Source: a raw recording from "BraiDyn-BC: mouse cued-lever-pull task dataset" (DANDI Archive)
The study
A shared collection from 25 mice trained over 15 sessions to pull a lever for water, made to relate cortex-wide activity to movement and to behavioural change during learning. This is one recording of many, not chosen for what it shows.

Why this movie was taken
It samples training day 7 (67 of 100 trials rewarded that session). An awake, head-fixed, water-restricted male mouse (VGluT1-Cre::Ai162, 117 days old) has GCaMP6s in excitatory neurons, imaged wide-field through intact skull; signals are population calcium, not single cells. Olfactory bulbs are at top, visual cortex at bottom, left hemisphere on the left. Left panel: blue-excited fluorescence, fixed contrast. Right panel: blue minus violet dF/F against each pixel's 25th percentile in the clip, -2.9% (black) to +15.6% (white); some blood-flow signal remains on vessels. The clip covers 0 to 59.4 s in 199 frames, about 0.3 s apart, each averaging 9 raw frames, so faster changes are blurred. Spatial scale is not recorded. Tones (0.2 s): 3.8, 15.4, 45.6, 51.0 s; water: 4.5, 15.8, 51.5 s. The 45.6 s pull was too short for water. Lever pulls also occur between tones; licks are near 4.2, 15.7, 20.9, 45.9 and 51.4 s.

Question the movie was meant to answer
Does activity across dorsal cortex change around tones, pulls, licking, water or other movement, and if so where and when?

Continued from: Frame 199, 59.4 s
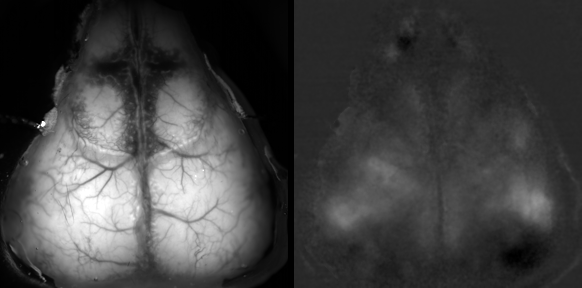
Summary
The dorsal cortex works as linked motor, somatosensory and visual networks whose excitatory populations repeatedly trade dominance, reported by GCaMP6s calcium. Limb and trunk somatosensory activity follows the lever: it rises on both sides within about 0.5 s of most uncued pulls (9.0, 10.4, 25.1, 29.7, 39.0, 41.1, 55.4, 57.5 s). Bilateral visual surges come mainly when the animal is still and not pulling (13.5, 29.1, 42.9–44.4 s), sometimes overlapping a limb bout (30.3 s). In the trials after the tones at 3.8, 15.4, 45.6 and 51.0 s, activity becomes widespread, with frontolateral motor and then limb and trunk cortex prominent. The limb phase is strong in rewarded trials (6.0, 17.1, 52.5 s) and similarly strong, again larger on the left, in the failed one (46.8 s). A self-initiated pull with licking at 20.9 s brings a similar sequence without tone or water. Quieting over about 1–2 s fits reduced firing plus slow GCaMP6s decay; a deep visual and whisker low follows the failed trial near 48.6 s. Sinus brightening probably inflates the broad rises, but limb activity outlasts it.

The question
Largely yes for movement, only partly for tone and reward. Cortical activity rises broadly at 4.2, 15.6, 45.9 and 51.3 s, each time in the frame where the lever pull begins and with licking, then in limb cortex. In the second and fourth trials the frame containing the tone shows no broad rise, which favours movement, although a cue response delayed by 0.2–0.3 s would look the same. Water is not needed (46.5 s), and neither tone nor water is needed at 20.1–22.2 s. Limb and posterior-lateral somatosensory cortex rises after 10 of 11 brief uncued pulls, more than expected by chance, and similar rises follow uncued pulls in another session of this mouse. Some frontal activity starts before tone or pull (3.0, 19.8, 50.7 s), as preparation or anticipation might; in other mice, widefield activity predicts self-initiated pulls seconds ahead (PMC9671502). Pull and licking start together in these trials, and four trials cannot separate them or show learning.

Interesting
1. Visual cortex surges on both sides while probable whisker cortex falls below baseline (29.1 s; similar at 24.9 s), mostly in still periods, and from 43.2 to 45.6 s it comes in pulses about 1.2 s apart, only the last with a tone. This could reflect competing internal or sensory states. The pattern is clear; its cause is uncertain. Pupil and whisker video, with recordings in darkness, would test it.

2. The olfactory bulbs swing strongly. They are low about 1 s after the tone in rewarded trials, but in the first they were low before it; in the failed trial they started low and climbed by 46.5 s. Drinking might interrupt sniffing, yet a collapse at 59.4 s needs no drinking, and in another session of this mouse they dipped after a failed trial without a lick. I am moderately sure of the timing and unsure of the cause; nasal airflow recording and odour-free air would test it.

3. The sinus brightens abruptly in every long pull with licking, but also, more weakly, at pulls without licks (9.0, 29.7 s), and another session of this mouse shows a strong surge with a pull and no lick. Licking or jaw movement is therefore not required. Bodily effort may squeeze blood from the sinus, which would let more fluorescence through; most dural vessels constrict when mice run (PMC4181491). I am fairly sure it is not mainly neural; calcium-independent fluorescence and vessel-diameter imaging would test it.

